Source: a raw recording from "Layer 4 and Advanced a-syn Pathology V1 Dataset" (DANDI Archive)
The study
Alpha-synuclein preformed fibrils, which seed Lewy-like aggregates, were injected into mouse primary visual cortex (V1), and neuronal calcium was imaged there in vivo: layer 4 in Scnn1a-Cre:GCaMP8s mice 3-6 months after injection, and advanced pathology in Thy1-jRGECO1a mice at 11-13 months.

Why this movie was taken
It is one of many runs collected to follow V1 activity, here a visual stimulation run (DG, read as drifting gratings) at 3 months in a live Scnn1a-Cre:GCaMP8s mouse. Stimulus times are not stored, and the file does not say whether the mouse got fibrils or was a control. Two-photon GCaMP8s, mainly in layer 4 excitatory neurons, brightens when they fire; it does not label aggregates. Left: fluorescence, fixed contrast. Right: dF/F of the same field against each pixel's 30th percentile, 0% (black) to +66% (white); fine speckle is noise, embossed edges are motion. The excerpt is raw frames 55-654 of 1500, acquired at 10 Hz, four averaged per frame: 150 frames, 0.4 s apart, 0-59.6 s on the clip clock. Frames were rigidly aligned and smoothed; averaging blurs fast events. Scale and depth are not given; orientation may be rotated or mirrored.

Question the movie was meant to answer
Which cells, if any, change fluorescence during the run, when, and are changes shared or independent between cells?

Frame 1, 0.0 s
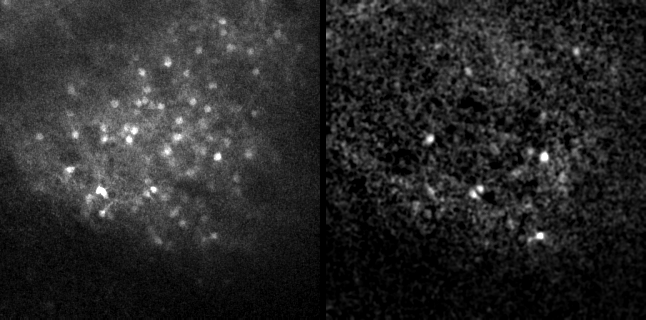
The cells here are mainly layer 4 excitatory neurons of mouse V1, the cortex's main recipients of visual input from the thalamus. In normal V1, thalamic drive and recurrent excitation, held in check by local inhibition, make these cells fire to particular visual features, so a drifting grating typically recruits a tuned subset rather than the whole population. Each spike opens voltage-gated calcium channels; the calcium binds GCaMP8s, and the soma brightens, then dims as calcium is cleared. The run probes whether such responses occur and how cells share them. The wider study asks whether alpha-synuclein seeding disturbs this activity, but this animal's treatment is unknown and aggregates are invisible here.

At this moment the population is sparsely active. Dozens of somata are visible, yet only about five stand well above their own baselines in dF/F, with a few weaker ones. The active cells are scattered among quiet neighbours, apart from one adjoining pair that is elevated together, which could reflect shared input or chance. The brightest soma in the fluorescence image shows little dF/F rise, so its brightness probably reflects high indicator expression or steadily raised calcium. Without stimulus times, evoked and spontaneous firing cannot be separated.

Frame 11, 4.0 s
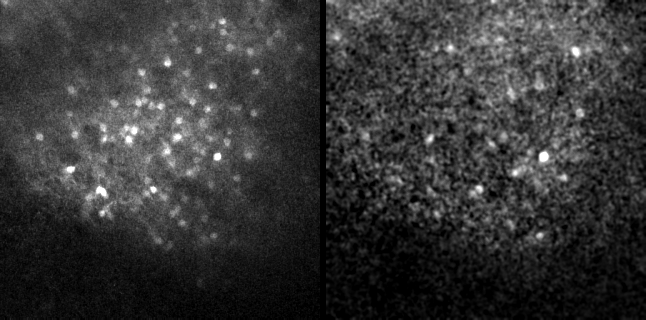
The active set turns over cell by cell instead of the population firing as one. One soma stays strongly elevated for the whole 4 s. In V1, GCaMP8s signals usually decay within about a second once firing stops (PMC10060165), so this neuron is probably firing repeatedly, though a slow baseline shift is possible. Two others that began bright, one toward the lower edge of the cell cluster and one on its opposite side, dim by about a third by 2.8 s but stay well above baseline, so their firing probably slows without stopping. The adjoining pair dims by about half by 2.4 s, then separates: one member recovers fully by 3.6 s while the other stays low, so any shared input does not lock them together.

Meanwhile a cell that flickered at 1.2-1.6 s brightens more strongly, peaks at 3.2 s and is already dimming at 4.0 s, as another near the far edge climbs to a strong signal. Staggered timing fits differently tuned or independently driven neurons.

From 2.4 to 4.0 s a diffuse rise also spreads between somata, strongest in the upper field. The cells' outlines do not change with it, so shared neuropil activity is the likelier reading, although a small focal shift cannot be excluded.

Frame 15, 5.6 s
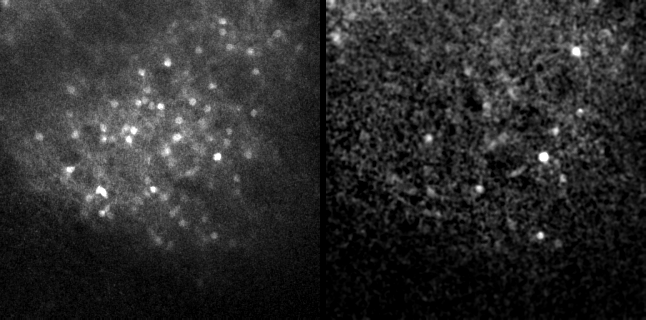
The diffuse rise between somata proves transient: it ebbs over these 1.6 s, leaving darker neuropil by 5.6 s, while several somata keep their signal. Those cells are therefore not simply carried by the shared component, which may reflect a brief wave of axonal and dendritic activity or a small focal shift that reversed.

The persistently active neuron never drops, and the far-edge cell that rose at 4.0 s dips slightly at 4.4 s, then stays high through 5.6 s. A soma at the lower border of the cluster also strengthens and holds. With GCaMP8s, such plateaus probably mean repeated spiking. Another cell, close to the persistent one, appears at 4.4 s, peaks around 4.8 s and is weaker by 5.6 s, more like a short burst. An elongated signal nearby fades over the same period; it could be a process or a motion-smeared soma.

Sustained and brief responses thus coexist among neighbours, which favours largely cell-specific drive, although stimulus timing remains unknown.

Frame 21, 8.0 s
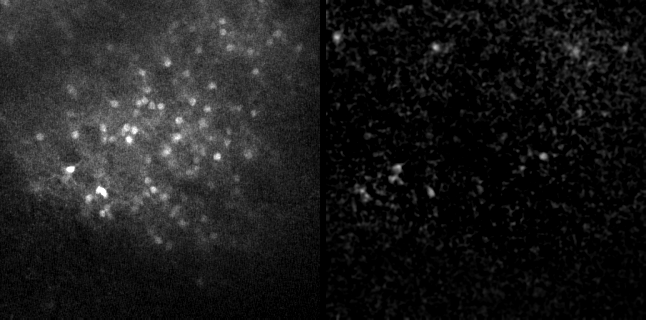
The sustained cells now wind down, ending what looked like prolonged firing. The persistently active neuron stays at its ceiling through 7.2 s, weakens at 7.6 s and has lost about half its signal by 8.0 s. The far-edge cell starts to decline slightly earlier, from 7.2 s, and the lower-border cell has already lost more than half by then. Probably spiking slows and calcium is pumped out faster than it enters, as would follow a loss of drive or stronger inhibition.

A second diffuse rise in the neuropil, around 6.4-6.8 s, ebbs over the same period, so part of the decline is shared. One upper-field soma runs against it, flaring at 7.6 s and weakening by 8.0 s, so cells still differ.

At 8.0 s the whole field dims by about 10% in one step, including its cell-poor margin. Somata that show little activity of their own lose only about half as much contrast, so the drop falls mostly on the diffuse signal and a simple loss of light explains it poorly. Waning neuropil activity, with its out-of-focus glow, is a reasonable cause. The far-edge signal is distorted at 7.6 s, so slight tissue movement may exaggerate its final fall.

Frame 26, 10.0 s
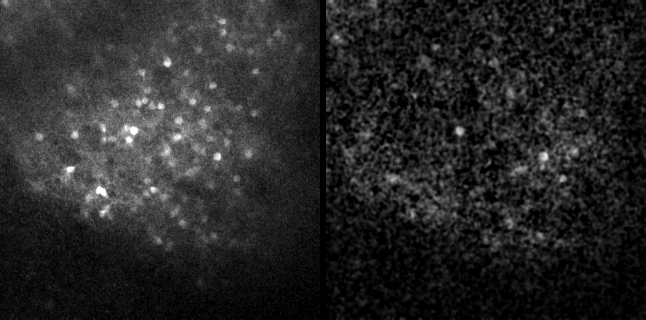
The population passes through a lull and then begins to re-engage. Through 8.8 s only a few scattered somata and patches stay above baseline, including an upper-field soma, probably the one noted at 7.6 s, which holds until 8.8 s and then stands out less as its surroundings brighten.

From 9.2 s one neuron in a tight central group climbs steadily to a clear peak at 10.0 s while its immediate neighbours show no matching rise, so it is probably firing repeatedly on its own drive. Toward the far side, a soma that had stayed weakly elevated through the lull brightens sharply only at 10.0 s, with a smaller neighbour appearing beside it.

The neuropil recovers over 9.6-10.0 s, most clearly along the lower border, consistent with returning shared axonal and dendritic input. Quiet somata regain a little contrast at the same time instead of blurring, so a change of focal plane is not needed to explain the rise.

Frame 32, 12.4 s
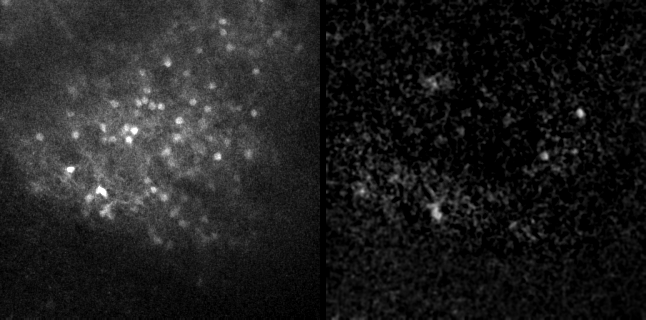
The re-engagement at 10.0 s breaks up into brief, staggered cell responses. The central neuron fades steadily and is near baseline by 12.0 s, as expected when a short bout of firing ends and calcium is cleared. As it declines, an upper-field soma builds from 10.8 s, peaks sharply at 11.6 s and has fallen by about half at 12.0 s and further by 12.4 s. The far-side soma outlasts both, weakening but still elevated at 12.4 s, so its drive is probably more sustained.

The neuropil is broadly raised at 11.2-11.6 s, strongest around a patch in the upper field, then drops across much of the field at 12.0 s, by about 7%. This second sudden drop comes 4 s after the one at 8.0 s. Against it, a far-edge soma that had been only weakly raised brightens abruptly at 12.4 s, also in raw fluorescence, which favours its own firing over shared input.

The patch beside the brightest soma is less trustworthy: it flares, turns dark at 11.6 s and returns elongated at 12.4 s, so local tissue movement probably contributes there.

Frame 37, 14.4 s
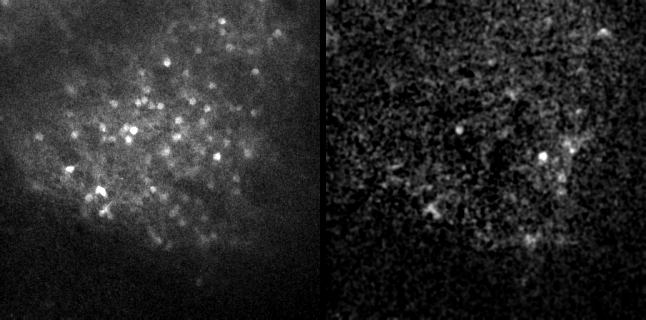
The population re-engages in a second, broader recruitment, again with each cell on its own schedule. The far-edge soma that jumped at 12.4 s peaks around 12.8-13.2 s and has lost more than half its signal by 14.4 s, as expected when a bout of firing ends and calcium is cleared. Meanwhile the far-side soma, still elevated from the earlier bout, climbs sharply at 13.6 s and stays very bright through 14.4 s, also in raw fluorescence, so it has probably resumed stronger, repeated spiking. A smaller soma near it jumps in the same frame and also stays raised through 14.4 s, so these two neighbours may share some drive. A central neuron, probably the one that peaked at 10.0 s, builds more gradually from 13.2 s. Single somata in the upper field flash at 14.0 and 14.4 s, suggesting brief bursts.

The neuropil rises across the upper and far field from 13.6 s, so shared input may be returning, though a focal shift could contribute. The far-edge cell's decline against that rise argues for cell-specific drive.

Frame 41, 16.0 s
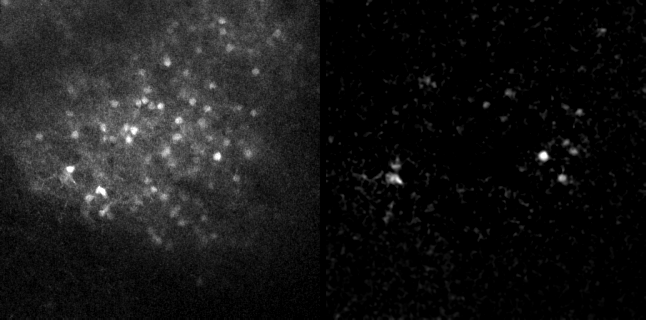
The far-side neuron keeps firing, probably repeatedly, while the activity around it falls away. It stays very bright from 14.4 to 16.0 s, well beyond the decay expected after a single brief burst. The central neuron peaks at 14.8 s, dims at 15.2 s and is close to its surroundings by 15.6 s, as calcium is cleared. A smaller soma beside the far-side cell remains elevated to 16.0 s, and a weak upper-field soma emerges at 15.2-15.6 s, so cells still start and stop separately.

The diffuse signal stays raised until 15.6 s, then falls by about 12% across the field within 0.4 s, leaving the far-side cell largely unaffected. Quiet somata keep nearly all their contrast, so dimmer light would not explain it; a loss of common synaptic drive in the neuropil fits better. Sudden drops have now come at 8.0, 12.0 and 16.0 s, an even 4 s spacing that would suit a repeating visual stimulus, though three events cannot prove it.

From 15.2 s a patch and a thin process beside a bright soma come into view, also in raw fluorescence. They appear before the collapse, so they do not explain it; local calcium entry or a slight focal shift could.

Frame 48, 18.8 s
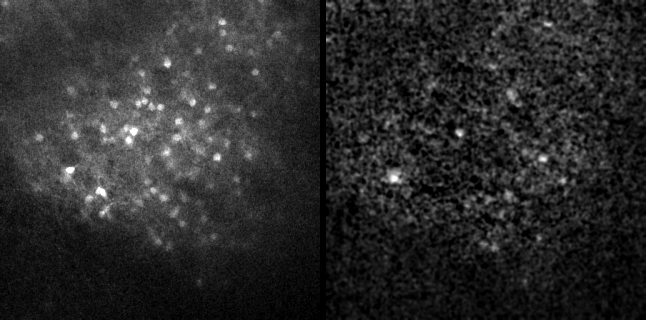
The far-side neuron's long bout winds down while other cells begin or keep up separate responses. Its dF/F falls, with a brief rebound at 17.2 s, to a low near 18.0 s, and its raw fluorescence dims too, so firing has probably slowed and calcium is being cleared; only a small part returns by 18.8 s. The strongest signal now comes from the patch below a bright soma that appeared at 15.2 s. It dips at 16.8 s, recovers at 17.2 s and is at its brightest by 18.4-18.8 s. It is probably a second cell or a proximal dendrite, although a slow focal drift could contribute. A lower-border soma appears around 17.6 s, peaks at 18.0 s and is mostly gone by 18.8 s, like a short burst. An upper-field soma is raised from 18.0 s through 18.8 s, and one neuron in the tight central group, probably the earlier responder, is strongest at 18.8 s. Staggered starts again favour cell-specific drive.

The background almost vanishes at 16.8 s, then climbs by about a quarter through 18.8 s, including at the cell-poor margin. Out-of-focus glow from active neuropil could reach that margin, but some change in light or focus cannot be excluded.

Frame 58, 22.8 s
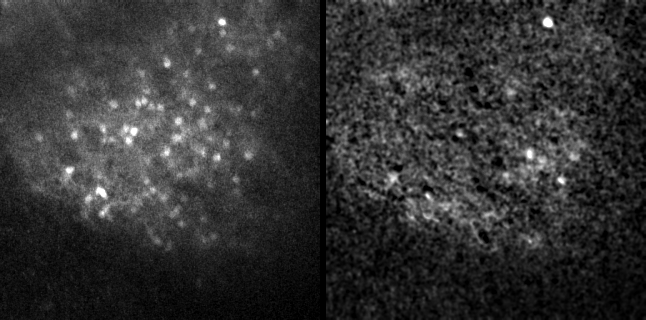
The population changes its active members again, led by a neuron near the upper edge. It climbs from 20.8 s, is very bright by 21.6 s and still high at 22.8 s, and its raw fluorescence also rises. Because it outlasts the decay expected after a brief burst, it is probably firing repeatedly.

The central neuron that lit up at 18.8 s is largely quiet by 19.6-20.0 s. Among neighbours on one side of the cluster, the far-side soma falls away at 19.6 s as another peaks, wanes and strengthens again by 22.8 s. A nearby cell switches on at 20.4 s and stays active through 22.8 s, and a lower-border cell peaks around 21.6 s. The patch at the opposite border loses about a third of its signal after 20.0 s but remains active and is strong again at 22.8 s. These separate schedules continue to favour cell-specific drive.

The neuropil is modest through 21.2 s, with no sudden drop at 20.0 s, so the 4 s spacing of earlier drops is not strict. It then rises in the upper field at 21.6 s and more widely by 22.8 s. Embossed edges along the lower border at 22.8 s indicate motion, so shared input is uncertain there.

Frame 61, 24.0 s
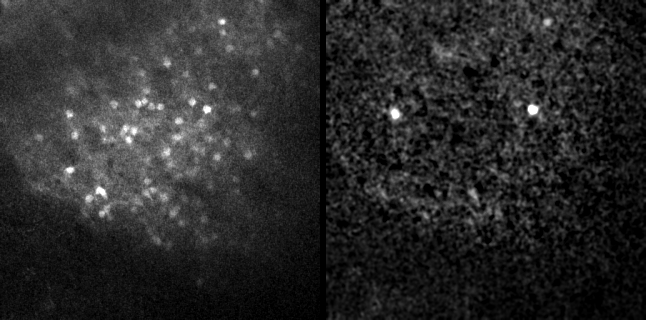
Much of the active set is replaced within 1.2 s. The upper-edge neuron winds down from 23.2 s but still holds a moderate signal at 24.0 s, so its firing has probably slowed and calcium is being cleared. The neighbours active on one side of the cluster at 22.8 s fade step by step and are near their surroundings by 24.0 s. A soma in the upper-central group flashes at 23.2 s and is gone by 24.0 s, like a brief burst. Lower-border signals peak at 23.6 s but are elongated, so motion may contribute.

By 24.0 s two widely separated somata on opposite flanks are strongly bright, also in raw fluorescence. One had been rising since 23.2 s, while the other jumps only at 24.0 s. Their overlap could mean shared tuning, which in mouse V1 is often scattered among distant cells, but one coincidence cannot show it. The tissue shifts more at this moment than anywhere before, though a displacement of this kind would not light two isolated cells so strongly.

The neuropil is broadly raised at 23.2 s, then falls by 24.0 s as these two cells climb, so they are not carried by the shared background.

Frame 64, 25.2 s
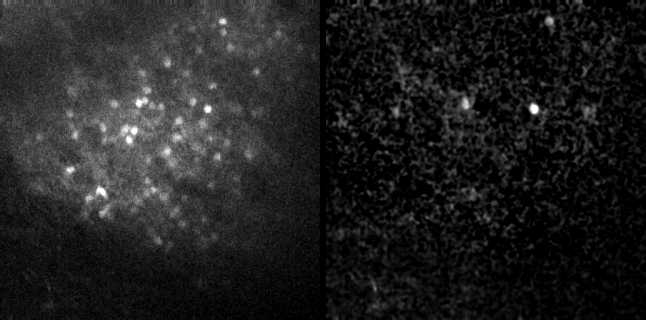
The two neurons that were bright together at 24.0 s now part ways. One dims steadily, losing about half its dF/F by 25.2 s while staying above baseline, and its raw fluorescence falls too. So slow a decline suggests firing that tapers off more than the clearance of a single burst. Its counterpart on the opposite flank stays very bright through 25.2 s and is probably still firing repeatedly. Their different courses weaken the case for tightly shared drive, although similarly tuned cells can differ in response duration.

A soma in the upper-central group brightens at 24.8 s, also in raw fluorescence, and is somewhat weaker at 25.2 s. The dark patch beside it suggests motion contributes to its shape, and the tissue is indeed displaced through this interval. The upper-edge neuron dips at 24.4 s and then returns to a moderate signal, so its wind-down is incomplete.

The neuropil dips, partly recovers at 24.8 s and falls again, while the flank cell stays high, again separating its activity from the shared background.

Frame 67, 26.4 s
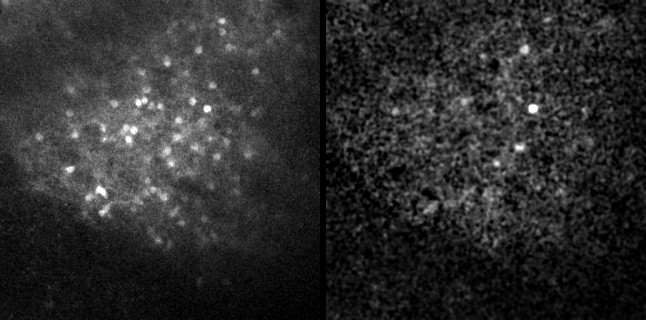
The flank neuron keeps firing while recruitment passes to other cells around it. Its dF/F dips at 26.0 s and is strong again at 26.4 s, over 2 s after it lit up, so renewed spiking is more likely than slow decay of one burst. The upper-central soma recovers at 25.6 s, so it too has more than one bout. The signal then includes an adjoining soma, which is the brighter of the two at 26.0 s, and both are weaker by 26.4 s. They may share some input, though motion could shift signal between such close cells.

Two other neurons on the flank cell's side of the cluster build from 25.6 s, and both are clear at 26.4 s. An upper-field soma appears only then, also in raw fluorescence, as the upper-edge neuron subsides to a weak signal. The opposite-flank partner of 24.0 s also brightens modestly again.

The neuropil rises first near the lower border, then more widely by 26.4 s. Shared input could contribute, but dark-edged patches there suggest motion too.

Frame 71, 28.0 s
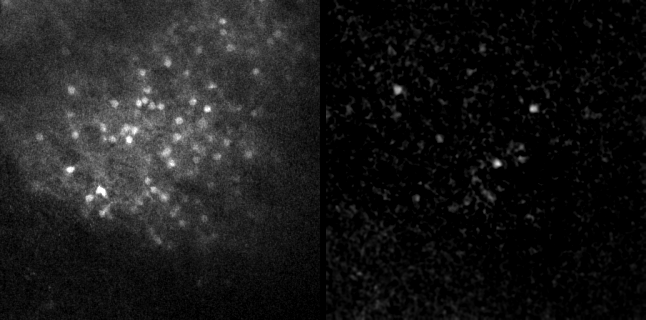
Activity passes from one neuron to another again, with opposite trends in close neighbours. Of the two cells building on the flank neuron's side, one fades from 26.8 s and is nearly gone by 28.0 s, while the other strengthens to a peak around 27.2-27.6 s. Their diverging courses favour separate drive over one common input. The upper-field soma dims steadily and is lost by 27.6 s, so it probably fired only briefly. The flank neuron stays very bright through 27.2 s, then weakens, probably as its prolonged firing slows and calcium is cleared. A soma on the opposite flank emerges faintly at 27.2 s and jumps at 27.6 s, also in raw fluorescence.

At 28.0 s the diffuse signal falls by about 11% within one frame and all three bright cells dim with it, so their final drop may be partly shared. The drop is again a multiple of 4 s after those at 8.0, 12.0 and 16.0 s, and the tissue's structure barely changes across it. A repeating input that ends abruptly, as with a cycling visual stimulus, now fits better than a chance focal shift.

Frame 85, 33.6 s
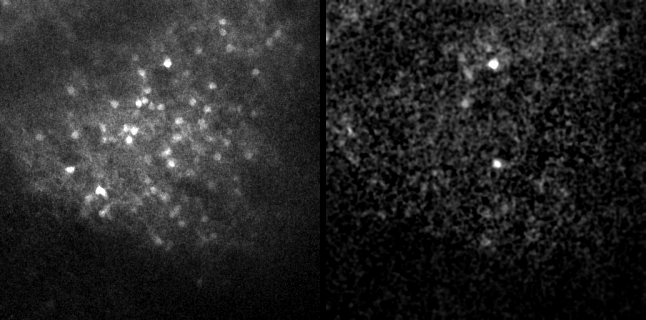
One neuron near the centre of the cluster, probably the cell that peaked around 27.2-27.6 s, now carries the most sustained response. It nearly disappears at 29.2 s, is at full strength by 30.0 s, dips by about a third at 32.0-32.4 s and recovers by 33.2 s. Both troughs follow a loss of the diffuse signal, so its firing probably comes in bouts that share some timing with the surrounding neuropil. The flank neuron fades slowly and is lost only at about 32 s, so its firing probably tapers off. Two somata close to it light up together at 29.2-29.6 s while the background is near its lowest, so their firing is their own.

Two touching upper-central somata take turns: one is elevated at 30.0-30.8 s, and its neighbour peaks at 31.6-32.0 s while the first is low; the first returns by 33.2 s. The sustained cell stays in place, so this looks like separate drive rather than motion.

An upper-field soma, raised at 30.8 s and silent at 32.0-32.4 s, is very bright by 33.2-33.6 s, also in raw fluorescence. The neuropil rises broadly at 30.8 s and again by 33.6 s, mainly in the upper field, so this cell's two bouts track the shared rises.

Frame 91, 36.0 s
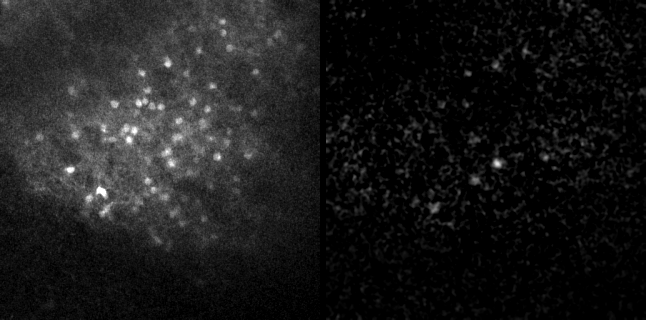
The neuron near the centre of the cluster keeps responding, while the upper-field soma winds down more slowly. That soma is still bright at 34.0 s, loses about 40% of its signal by 34.8 s and holds there until 35.6 s, falling to a weak signal only at 36.0 s. Its decline while the diffuse signal is still raised is therefore its own, probably because firing slows. The patch of neuropil around it fades too, and could be local dendrites and axons or out-of-focus glow.

The sustained neuron dips at 34.4-34.8 s and recovers by 35.2 s, about 5 s after it became strong, which favours renewed spiking over slow decay. A central-group soma flashes at 34.0 s, a neighbour of the upper-field cell is raised at 34.8-35.2 s, and a soma beside the sustained neuron emerges at 35.2-35.6 s.

The diffuse signal moves toward the lower border, then falls by about 9% at 36.0 s, 8 s after the drop at 28.0 s and so again in step with a 4 s cycle. Cell outlines do not change with it, which supports paced neuropil activity over a focal shift. The sustained neuron loses only part of its signal.

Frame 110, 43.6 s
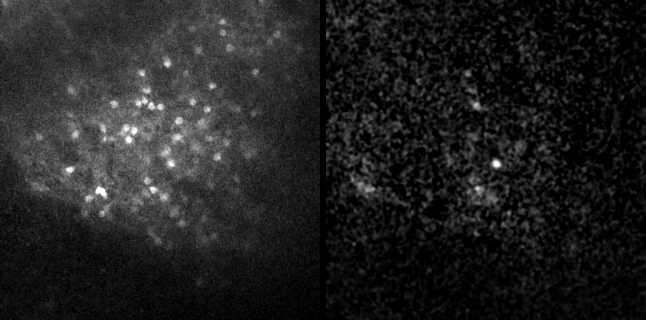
The neuron near the centre of the cluster turns out to be intermittently rather than continuously active. It sinks to a weak signal at 37.2 s, returns from 37.6 s, is almost lost at 40.4 s, then is strong again from 41.2 s and still near its brightest at 43.6 s. Calcium left from one burst could not produce such returns, so it probably fires in repeated bouts. Its troughs lie just over 1 s and 0.4 s after 36.0 and 40.0 s, as its earlier ones at 29.2 and 32.0-32.4 s fell soon after 28 and 32 s, so its bouts are probably paced by the same 4 s cycle as the diffuse signal.

Other cells keep separate schedules. Two adjoining somata on the far flank are elevated at 37.2 s and weaker by 38.4 s. An upper-field soma is raised at 38.8 s, bright at 42.4 s and back near baseline by 43.2 s, while an upper-central soma builds from 41.2 s to a peak at 43.2 s. A lower-central soma appears at 43.6 s, in raw fluorescence too.

The diffuse signal rises modestly by 43.6 s, so some shared input is possible, but the upper-field cell falls against it. The border patch at 40.0 and 43.6 s has no clear soma and could be neuropil or motion.

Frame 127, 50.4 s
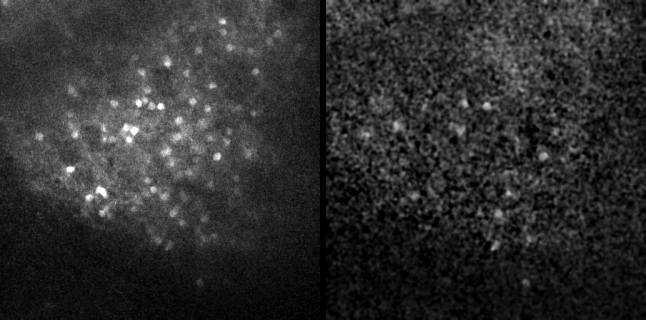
The long-active central neuron finally winds down, and weaker responses spread among other cells. Its signal first drops at 44.0 s, when the diffuse signal almost vanishes, again on the 4 s cycle, so that step is partly shared. It partly rebounds at 45.2 s, then fades to near baseline by 50.0 s despite a broad background rise, so its repeated firing has probably subsided.

Neighbouring upper-central somata become active in turn: one peaks at 46.0 s, it and the next are modestly elevated at 48.0 s, and the second outlasts the first and is strongest at 50.4 s, when a third soma of the group joins it. An upper-field soma is clear at 46.0-47.2 s, then fades. Several lower-field cells emerge at 48.0-49.2 s, and somata on opposite flanks are raised by 50.4 s, also in raw fluorescence. Staggered timing still favours cell-specific drive.

The diffuse rise at 50.4 s, strongest in the upper field, is probably neuropil activity, although a light-level change could add to it.

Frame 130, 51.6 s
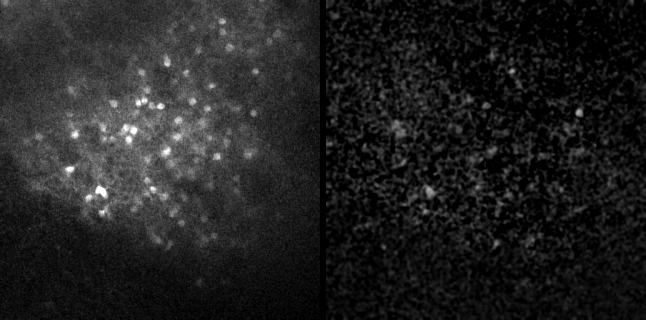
The broad rise drains away and most of the earlier responders wind down with it, while one neuron at the edge of the cluster runs against the trend. That soma rises from 50.8 s and is strongest at 51.6 s, also in raw fluorescence, as the diffuse signal falls by more than half, so its calcium rise is probably its own.

The flank cell on the same side, bright at 50.4 s, weakens at 50.8 s and is mostly lost by 51.2 s, dimming in raw fluorescence too, as fits calcium clearance. A central soma peaks at 50.8 s and then fades. The two raised upper-central somata part, the first dropping by 51.2 s while the second stays elevated to 51.6 s.

The diffuse signal in the upper field shrinks to a patch by 51.2 s, leaving a small soma-like spot. Waning neuropil activity could explain this. A signal beside the brightest soma grows as the background falls, without any wider change in the tissue's structure, so a local response there is possible, though motion beside so bright a cell can mimic one.

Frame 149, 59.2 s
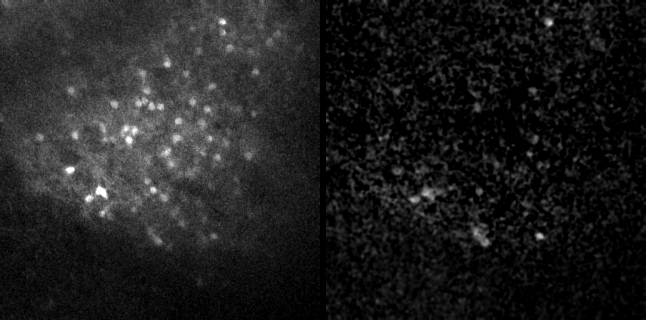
Recruitment passes to a new, scattered set of neurons, two of which rise and fall partly in parallel. The edge soma of 51.6 s fades by 52.8 s, while a second far-edge soma fires briefly at 52.0-52.4 s. A lower-central neuron climbs from 52.8 s, is strongest at 54.4-54.8 s and is lost by 56.4 s. A lower-border soma beside the brightest cell is active from 54.0 s, peaks at 55.6 s and then drops out, so these bouts overlap without sharing a full time course.

A neuron near the upper edge and a distant lower-flank neuron are both raised at 54.0-55.2 s, lost at 56.4-56.8 s and very bright at 58.0 s. In detail they differ: the upper-edge cell starts earlier and fades before the gap, and it peaks at 58.8 s just as the other dips. Shared tuning or input is possible, but timing is not identical.

Their common gap follows a diffuse drop of about 7% at 56.0 s, once more a multiple of 4 s from the earlier drops, with no unusual change in the tissue. A lull in a repeating drive is therefore likelier than a chance light or focal change. Their return far exceeds the background's, favouring real firing.

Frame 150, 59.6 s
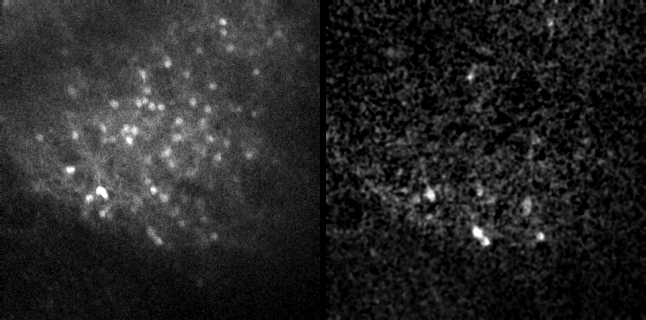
The clip ends with recruitment shifting again, and the two neurons that had been active together move apart. The upper-edge neuron loses about a third of its dF/F and keeps a moderate signal, as expected when firing slows, while the distant lower-flank neuron brightens further. This weakens the case for tightly shared drive, although similarly tuned cells can differ in response duration.

An adjoining pair at the lower border, blurred and modest at 59.2 s, becomes very bright within 0.4 s, and a small upper-field soma appears. Both could be new bursts. However, a process beside the brightest soma comes into view in raw fluorescence, and the tissue's fine structure has been slightly displaced since about 57.6 s. Movement could therefore exaggerate these rises, and no later frame tests whether they persist.

Over the minute, somatic activity is sparse, staggered and largely cell-specific, set against a shared diffuse signal that repeatedly falls on a 4 s cycle and is probably paced neuropil activity.

